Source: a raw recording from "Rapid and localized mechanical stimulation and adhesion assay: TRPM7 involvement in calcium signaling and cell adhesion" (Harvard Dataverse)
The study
The authors vibrate the soft gel beside human umbilical vein endothelial cells (HUVECs) with a glass probe and record intracellular calcium. One series varies gel coating; the other compares siRNA against the ion channel TRPM7 with non-targeting siRNA. Cell adhesion was measured separately.

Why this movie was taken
It is one of many recordings in the siRNA series, on the TRPM7 siRNA side (siRNA given 2 days earlier), and was not chosen for what it shows. The gel is fibronectin-coated 20 kPa polyacrylamide, at 37 °C. Left: DIC. Right: same field, YPet/ECFP ratio of the Cameleon FRET sensor, higher meaning more calcium (blue 1.5 or less, cyan 2.0, green 2.7, yellow 3.7, red 5 or more). Brightness follows sensor fluorescence; colour in dim areas is unreliable. 40x widefield, pixel size not recorded. 51 unevenly spaced frames cover 0-1256 s: about 30 s apart at baseline, about 5-10 s after each stimulus, then slower. Stimuli are logged between frames 5 and 6 (120-255 s), 19 and 20 (488-570 s), and 37 and 38 (875-1000 s). Imaging was paused then, so the vibration is not filmed and the probe position is not logged. Contrast is fixed, with no bleach or drift correction.

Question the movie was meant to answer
Does calcium in a TRPM7 siRNA-treated cell change after local vibration of its substrate, and if so where, when and how much?

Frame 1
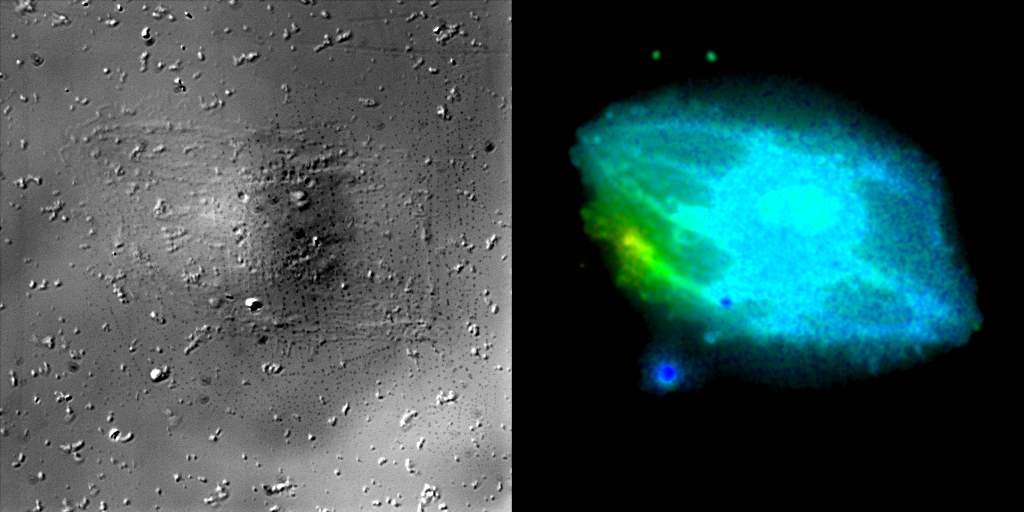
A single endothelial cell lies well spread on fibronectin-coated gel, which its integrins grip through adhesions linked to contractile actin. In endothelial cells generally, cytosolic calcium is kept low by pumps that export it or return it to the ER, and rises when plasma membrane channels open or IP3 receptors release ER stores. In HUVECs on vibrated gels, the response needs extracellular calcium and is weakened by blockers of stretch-activated channels, PLC inhibition or ER depletion [PMC3203865]. TRPM7, a calcium- and magnesium-permeable channel fused to a kinase, is one candidate entry route. This cell received siRNA against it, though the movie cannot show how much channel remains. Vibrating the gel will test whether substrate force still raises calcium.

Before any stimulus, most of the cell sits at a fairly even Cameleon ratio near 2, consistent with resting calcium. The brighter central oval is probably the thick nuclear region, where more sensor lies in the light path. The cell is not uniform, however: one stretch of its margin already reads about 2.7 to 3.4, grading into the resting interior. That could be local calcium entry or release held in place by buffering and pumps, but a fixed ratio offset at this edge is also possible. Later baseline frames should help: a calcium signal may fluctuate, whereas an offset should persist. Either way, a later high ratio here would not by itself indicate a response to vibration.

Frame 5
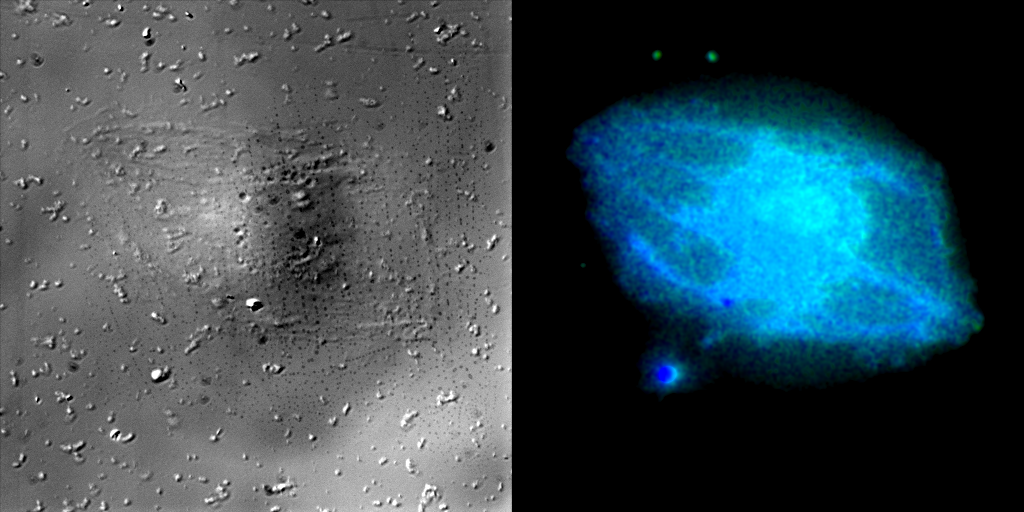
The cell has cleared a spontaneous, local calcium elevation before any vibration. The margin that read up to about 3.4 is down to about 1.9 by the next frame, logged at 30 s, then falls slightly below the neighbouring cytoplasm and stays there through 120 s. This rules out a fixed ratio offset at that edge. Probably a brief opening of membrane channels or IP3 receptors ended, and buffers, diffusion, PMCA and SERCA removed the calcium. No wave crosses the cell in the sampled frames, and the margin does not visibly retract. TRPM7 siRNA has therefore not abolished local calcium signalling, though the source cannot be identified.

The rest of the cell drifts more slowly, from about 2 to about 1.85, with the larger fall toward the same flank. Calcium is probably settling after the local signal, since most of the fall comes in the first minute. YPet bleaching would also lower the ratio, but sister recordings from this series show no such fall over the same baseline, so it is probably minor. The nuclear region keeps a slightly higher ratio, so thickness alone does not explain it. Later responses must be judged against this falling baseline and the cell's ability to signal unprovoked.

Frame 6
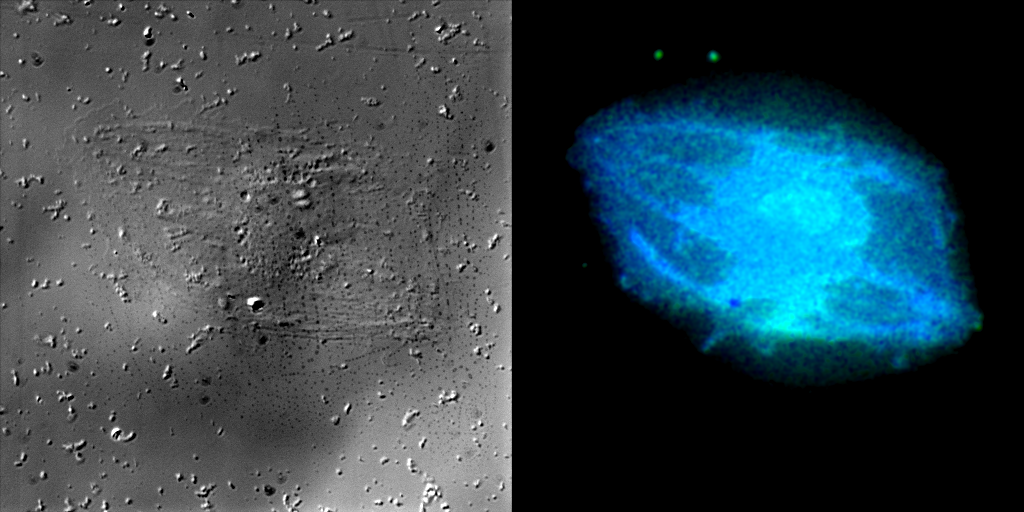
The cell has now been through the first vibration without a cell-wide calcium rise that lasts into this frame, logged at 255 s. Most cytoplasm stays at a ratio near 1.85, and the flanks read slightly lower, much as before.

One exception is a patch beside the central part of the lower margin, where the ratio rises from about 1.84 to about 1.97, with small spots near 2.1. It stands slightly above its surroundings and covers less than a tenth of the cell. Channels or IP3 receptors there may be raising calcium locally, but the change is small and focus has shifted, so later frames must confirm it. A larger transient could also have been buffered and pumped away during the pause.

Force probably reached the cell from this same side. A loose fluorescent body lying just off the lower margin has been swept away, and particles on the gel beyond that margin have moved, which is indirect evidence because the probe's position was not logged. The cell keeps its spread outline and parallel fibres, probably actin stress fibres, so its adhesions have not detached on a visible scale.

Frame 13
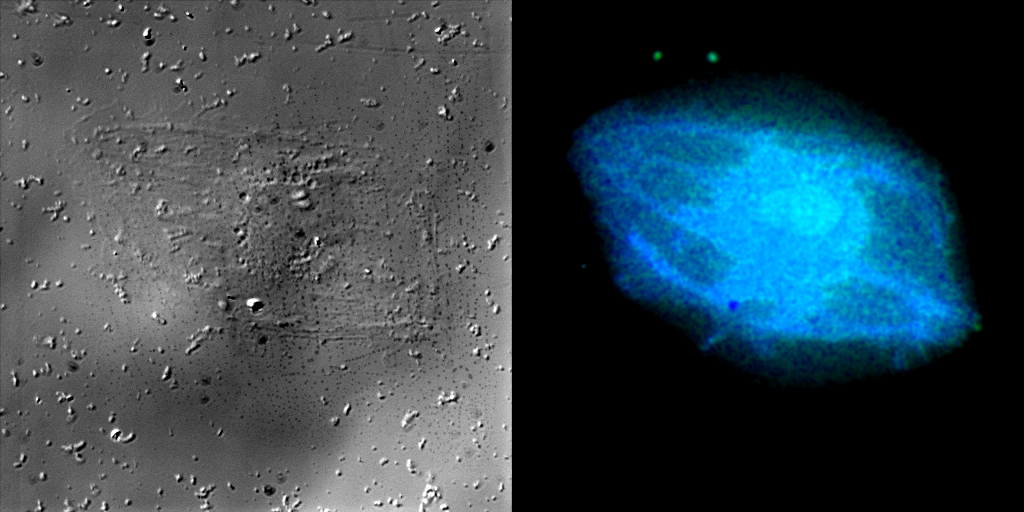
The cell is clearing the small calcium elevation at its lower margin, which supports reading that patch as a real local signal. The ratio there, just under 2 after the vibration, falls frame by frame, shrinks to a thin strip along the edge, and matches its surroundings by about 290 s on the log. The excess halves in roughly 10 s and is gone in about 35 s, a pace that suits removal by buffers, PMCA and SERCA once entry or release has stopped. The patch shrinks in place and no wave spreads from it. It could be the tail of a response to vibration, but the onset was unfilmed and this cell also signals spontaneously.

The surrounding cytoplasm and the nuclear region barely change over the same frames, each losing about 0.03, so whole-cell drift or bleaching cannot explain the local loss. The outline and fibres hold, so visible adhesion remains intact.

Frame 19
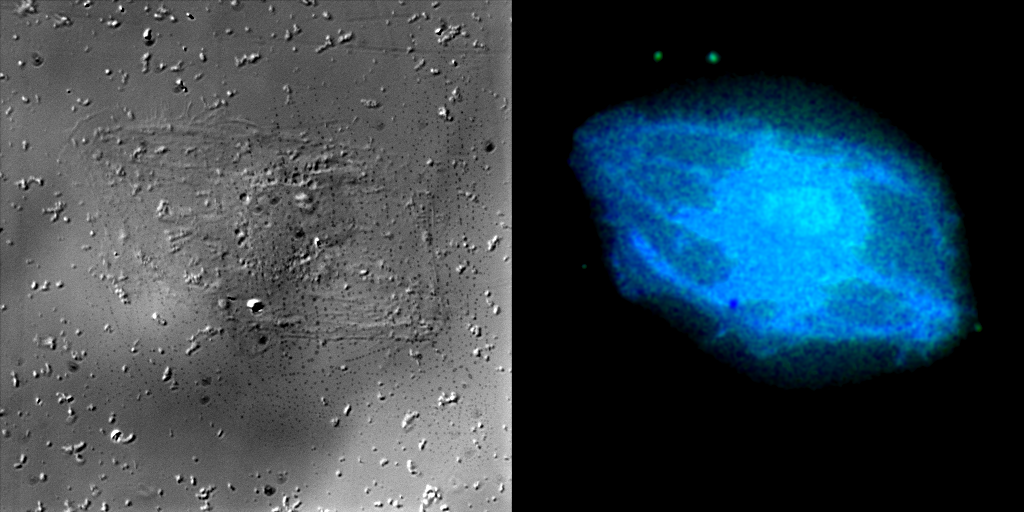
The cell has settled into a quiet calcium state, with no new local rise and no wave in the sampled frames. Most cytoplasm holds near a ratio of 1.8 and the lower margin patch does not return, so entry and release are probably balanced again by PMCA and SERCA. The nuclear region still reads a little higher, falling only from about 1.88 to 1.85. This slow loss fits residual settling or slight YPet bleaching better than the end of a discrete signal. Brief events could fall between the sparser frames here.

The edge is less static than the calcium. From about 370 to 460 s the thin margin at the lower right corner draws back from a speck on the gel that it had been touching, a thin projection at the lower margin fades, and curved membrane folds become clearer along the upper left margin. These probably reflect small retractions and ruffles remodelling, though focus may contribute, and no calcium change accompanies them. The fibres and overall spread persist.

The last frame of this interval, logged at 488 s, supplies the baseline for the second vibration.

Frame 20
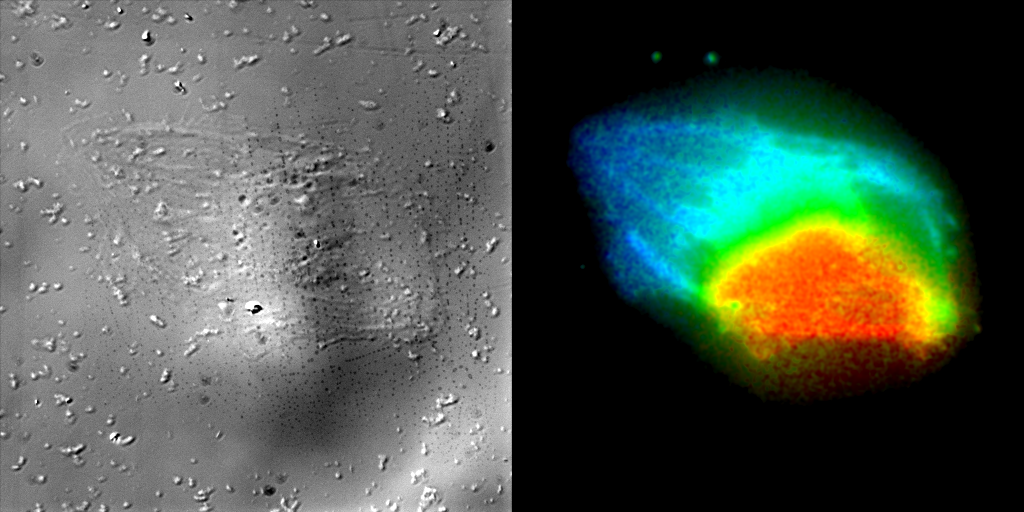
The cell now holds a large, sharply polarised calcium rise, filmed first after the second vibration and logged at 570 s. The lower part of the cell has gone from about 1.8 to a nearly flat plateau at 4.4 to 4.6, reaching from the lower margin into the lower half of the nuclear region. The ratio then drops steeply across the nuclear region, from about 4.2 on its lower side to 2.7 on its upper side, and tapers to baseline at the far upper left flank. This far exceeds earlier fluctuations, and drift or bleaching would not raise the ratio.

A flat plateau with a steep edge is not what simple diffusion from the margin would give. IP3-triggered ER release may have carried calcium inward behind entry through stretch-activated channels, or the sensor may be near saturation and flatten the peak; a small membrane tear is also possible. In other HUVECs on vibrated gels, entry comes first and PLC with ER stores extends it [PMC3203865]. One frame cannot separate an advancing wave from a standing gradient. The small patch after the first vibration lay on this same side, and particles on the gel beyond the lower right have moved again, so force probably arrives here. If TRPM7 was depleted, other routes suffice. The cell stays spread and has not visibly detached.

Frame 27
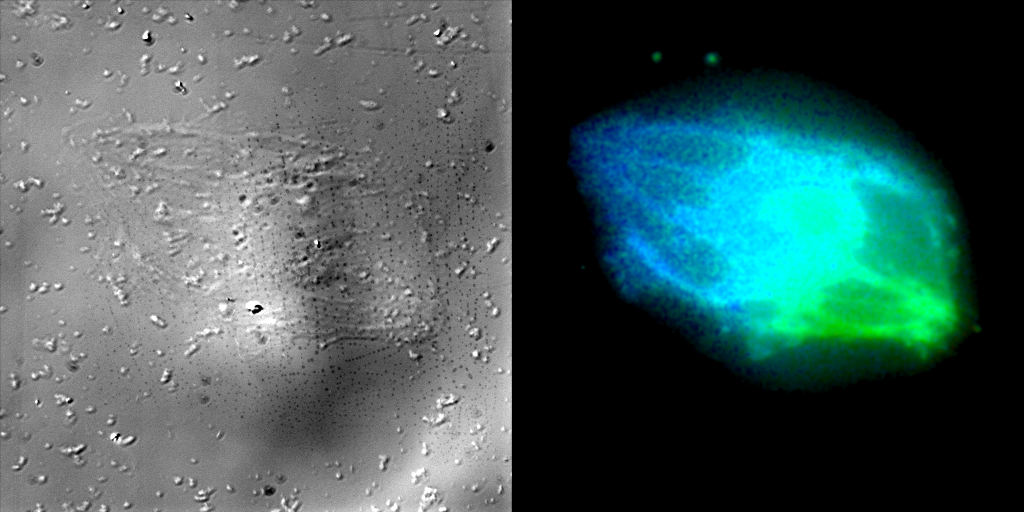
The cell is now clearing the large calcium rise, and clearance outpaces any spread. The lower side falls from a ratio of about 4.5 to about 2.5 in 46 s on the log, with a nearly steady loss at first and a slower one later. Within 5 to 10 s the steep step across the nuclear region collapses: its lower half drops from about 4.2 to 2.9 while its upper half peaks only briefly, near 2.9. The right flank climbs to about 2.6 and the left margin to about 1.9 before both fall. That suggests diffusion down the gradient alongside removal by PMCA, SERCA and perhaps mitochondria, rather than a front that renews itself.

At its widest the rise exceeds a tenth of baseline over about four fifths of the cell, but the upper left flank hardly changes, so the signal stays strongly polarised, although its onset is unseen. The highest ratio moves from the lower centre toward the lower right margin, which clears most slowly while the nuclear region drops to just above 2. Entry or release may continue longest there, or that thin corner may exchange calcium poorly with the rest of the cell. Recovery without gross retraction makes a persistent open tear unlikely; stretch-activated channels, IP3-driven release or a quickly resealed tear remain possible.

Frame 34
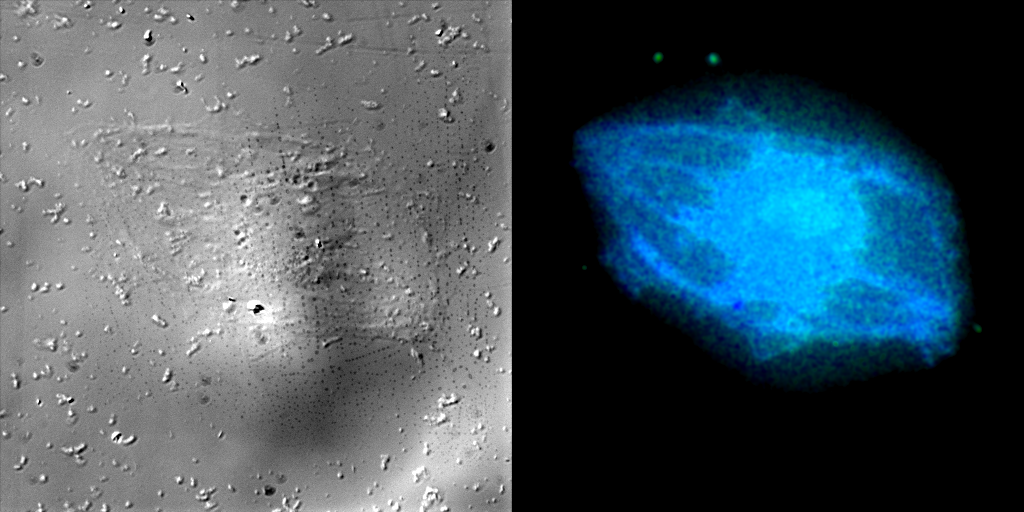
The cell finishes clearing the second calcium rise and returns to about its pre-vibration state. The lower right margin stays highest while it falls from about 2.3 to 2.1 by 635 s on the log. It is below 2 by 665 s, within 95 s of the first frame after the vibration, and by 695 s it is level with the pre-vibration reading. A source there has probably closed or weakened enough for PMCA and SERCA to outpace it; PMCA, activated by calcium-calmodulin, may stay fast for a while.

The gradient has reversed: this margin now reads about 1.8, slightly below the nuclear region. That matches the earlier resting pattern, so a true undershoot is not established. The lower central edge brightens very slightly in the last frame, too little to call a new signal.

The cell remains spread with its fibres visible, and a short spike persists at the lower right corner, probably membrane left attached to the gel as the thin edge draws back slightly. It therefore recovered without gross detachment or lasting calcium overload, further arguing against an unsealed tear.

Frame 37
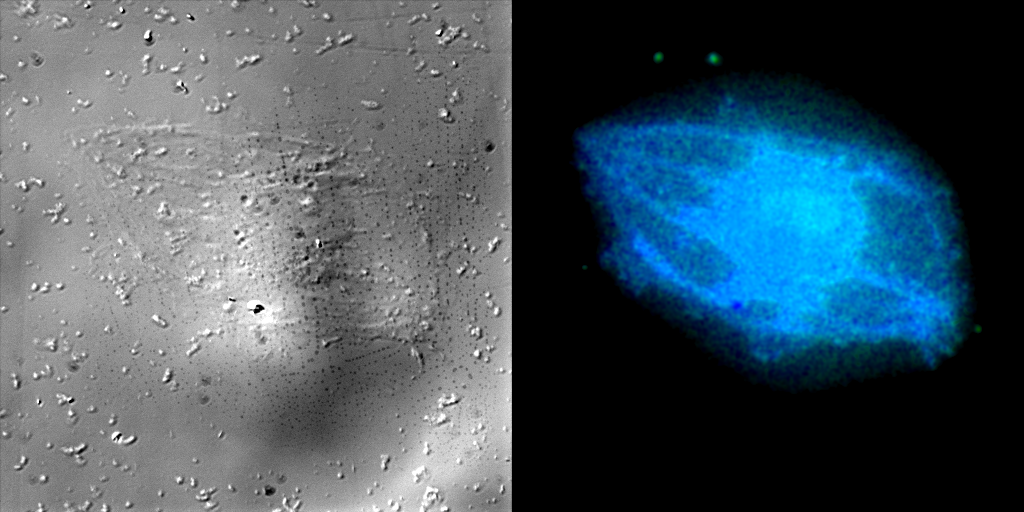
The cell stays in a quiet calcium state, and nothing in these four frames qualifies as a new signal. The slight brightening at the lower central edge in the previous frame is gone by the next one and does not return, so it was either a very small local event or flicker. The margin that carried the large rise holds just below a ratio of 2, with the nuclear region slightly above it. Entry and release there now appear balanced by PMCA and SERCA, with no sign of rebound or oscillation, although brief events could fall between frames.

The curved folds at the upper left margin become a little clearer, probably through slow membrane remodelling, though focus may contribute. The fibres and spread outline persist, so the cell probably still grips the gel and can transmit force.

By the log this is the thirty-seventh frame, near 875 s, and so the baseline for the third vibration. That stimulus will test whether the same lower side responds again.

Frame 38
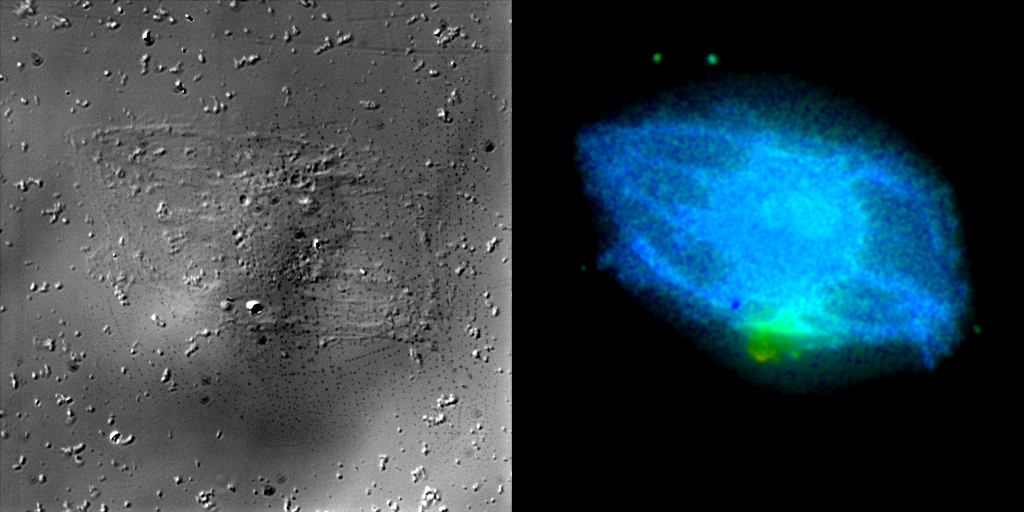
The cell now holds a confined calcium rise at its lower central margin, filmed first after the third vibration and logged at 1000 s. The margin has gone from about 1.8 to about 2.2-3.0, with a small spot just inside the edge reaching about 3.2. The elevation covers only about 6% of the cell and fades before the nuclear region, and the rest of the cell stays at baseline.

All three vibrations have now been followed by elevation on this lower side, which strengthens the link to stimulation and suggests that force arrives here or that the edge is especially sensitive. Spontaneous signalling still prevents certainty for any single event. The steep gradient fits local entry through stretch-activated channels or local IP3-triggered release, held in place by buffers and pumps; a small tear is also possible. Responses this confined are what other HUVECs mostly show when stretch-activated channels, PLC or ER stores are blocked, but also what a fifth of untreated cells show [PMC3203865]. This rise is smaller than the second, but its peak may have been missed in the unfilmed pause, so desensitisation cannot be inferred. The fibres and spread shape persist, without visible detachment.

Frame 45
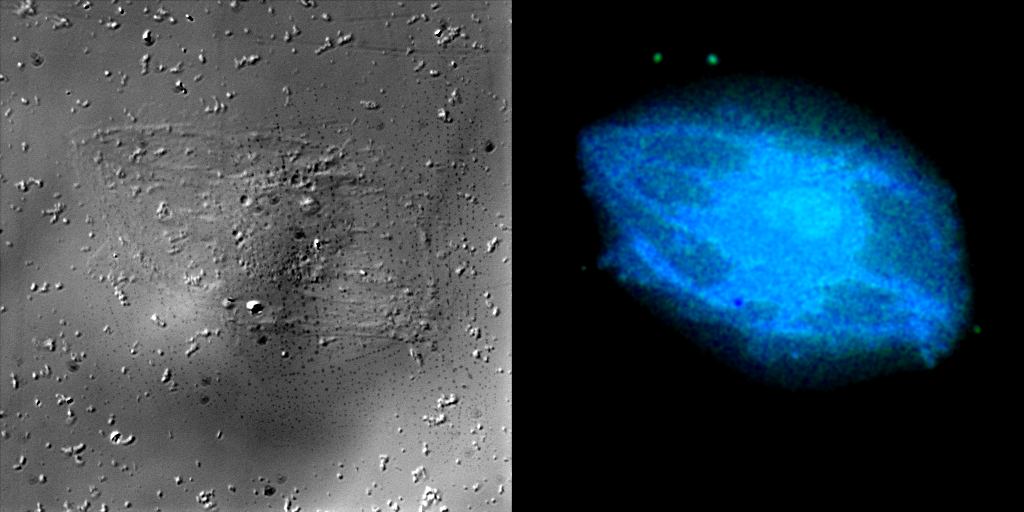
The cell clears the third calcium rise within 28 s on the log, and the signal stays confined to the lower central margin. The edge spot falls first, from about 3.2 to 2.9 in 6 s, while the adjoining cytoplasm briefly holds or rises slightly. That is consistent with a little calcium diffusing inward from an edge source that is already closing. The whole patch then shrinks in place, with a small rounded piece of margin the last to stay above 2, before matching its surroundings by 1028 s.

The excess halves in about 12 s, against roughly 16 to 23 s on the lower side after the second vibration, as expected if PMCA, SERCA and buffers handled a smaller load. No wave reaches the nuclear region or far flank. The rounded piece could be a bleb or a thin protrusion with poor diffusional exchange, but it is too dim to tell. The rapid recovery and intact fibres again argue against an open tear, without separating channel entry from store release.

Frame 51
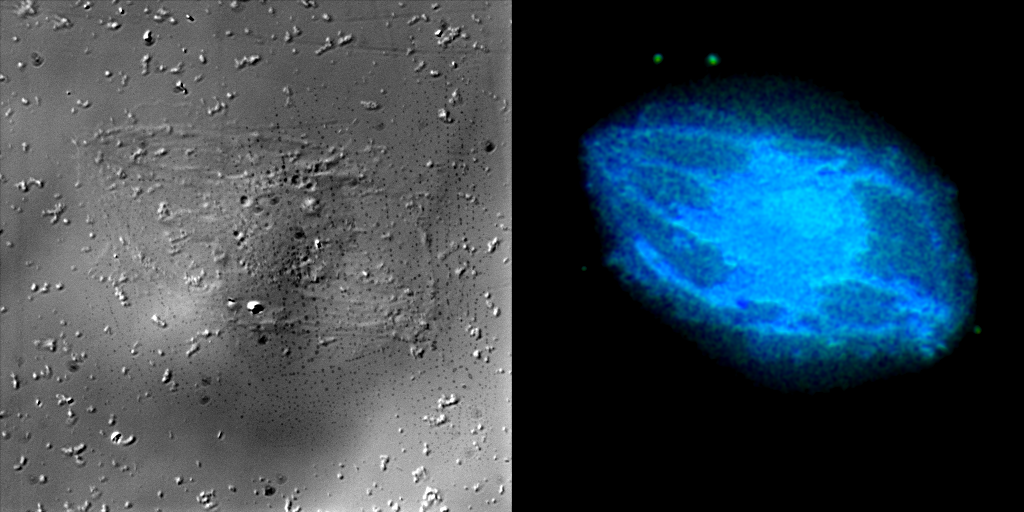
The cell ends the recording in its resting calcium state, with no late rebound, oscillation or wave in the sampled frames. The lower central margin stays near a ratio of 1.8 and the nuclear region slightly above it, so PMCA and SERCA probably again balance any entry or release. A speck at that margin appears in one frame only, too brief and small to count as a signal. In the last frame, paired high and low lines along the folds probably reflect slight misalignment of the YPet and ECFP images rather than calcium.

Small projections on the lower left margin and at the lower right corner both shorten, probably by local membrane retraction, while the broad spread shape and fibres persist.

Overall, this siRNA-treated cell showed small, large and then moderate lower-side elevations after the three vibrations, each reversible. Some mechanically linked signalling probably survives, but residual TRPM7, other channels and store release cannot be separated here, and one cell without its control cannot show whether the siRNA weakened the response.

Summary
The endothelial cell grips fibronectin through adhesions and stress fibres that can pass gel movement to channels and signalling proteins. Its cytosolic calcium reflects entry and ER release balanced against buffering, PMCA and SERCA. Times here are logged times. At 0 s one flank was spontaneously elevated, to a ratio of about 3-3.4, and it cleared by 30 s. A small patch on the lower margin followed the first vibration (255 s, about 1.97 against 1.84) and faded in about 35 s. The second was followed by a plateau of about 4.5 over the lower side (570 s), ending in a steep drop across the nuclear region and near baseline at the far flank. Calcium spread slightly while the lower side fell to about 2.5 by 616 s, and it was below 2 by 665 s. A confined rise to about 2.2-3.2 followed the third (1000 s) and cleared by 1028 s. The cell ended at rest (1256 s), still spread, with a ratio of about 1.8 against nearly 2 at the start. Most of that fall came in the first minute, after the spontaneous signal, and sister recordings show no similar baseline fall, so bleaching is probably a minor part of it.

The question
Partly answered. Local calcium is elevated after each vibration, always on the lower side: about 1.97 in frame 6, about 4.5 in frame 20 and about 2.2-3.2 in frame 38. Frames 5, 19 and 37 give the preceding baselines, near 1.8. The second rise is convincing, the third probable and the first doubtful, because this cell also signals spontaneously. Particles on the gel beyond the lower margin moved across the first two vibrations, which suggests the probe landed on that side. Onset, true peak and spread during vibration are unseen. Imaging is said to have resumed as soon as the probe was lifted, but with excess calcium halving in about 10 to 20 s, even a short delay would lower the first reading, so the three sizes need not reflect sensitivity. In other recordings of the series, cells given TRPM7 siRNA range from local to cell-wide rises and the two non-targeting cells from barely responding to a rise through most of the cell, so a single cell cannot show a TRPM7 effect. Without a knockdown measurement, TRPM7's contribution remains unknown.

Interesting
1. The spontaneous elevation at 0 s occupied a different stretch of margin from the post-vibration rises. The cell may have several calcium-competent edges, with force selecting which one acts. The separation is clear, but its meaning is uncertain because there was only one such event. Moving the probe around the same cell would test whether the response follows force or a fixed site.

2. The large rise exceeded a tenth of baseline over about four fifths of the cell, yet hardly reached the far flank. Earlier work called a response global when the far side reached over half the near response, which 80% of untreated HUVECs did; most cells were local when stretch-activated channels (with gadolinium), PLC, ER stores or myosin contractility were blocked [PMC3203865]. By that measure every rise here is local. In human mesenchymal stem cells, TRPM7 siRNA cut force-induced calcium oscillations from 9 of 20 cells to 1 of 21 [PMC4337650], so weak ER release after TRPM7 loss is a plausible reading. A fifth of untreated HUVECs were local too, and an early wave could have been missed. My confidence is moderate for the polarity and low for the cause. Continuous imaging of knockdown and control cells, with and without IP3-receptor block, would test it.

3. The thin edge at the lower right corner draws back before the second vibration, without a calcium change, and a spike there is present through the large rise, longest near the third vibration and shorter by the end. Since the edge moved first, the calcium rise need not have caused it; slow retraction leaving an attached fibre, or focus, could produce the same picture. My confidence is low. Imaging membrane and actin markers with and without calcium buffering by BAPTA would test the link.

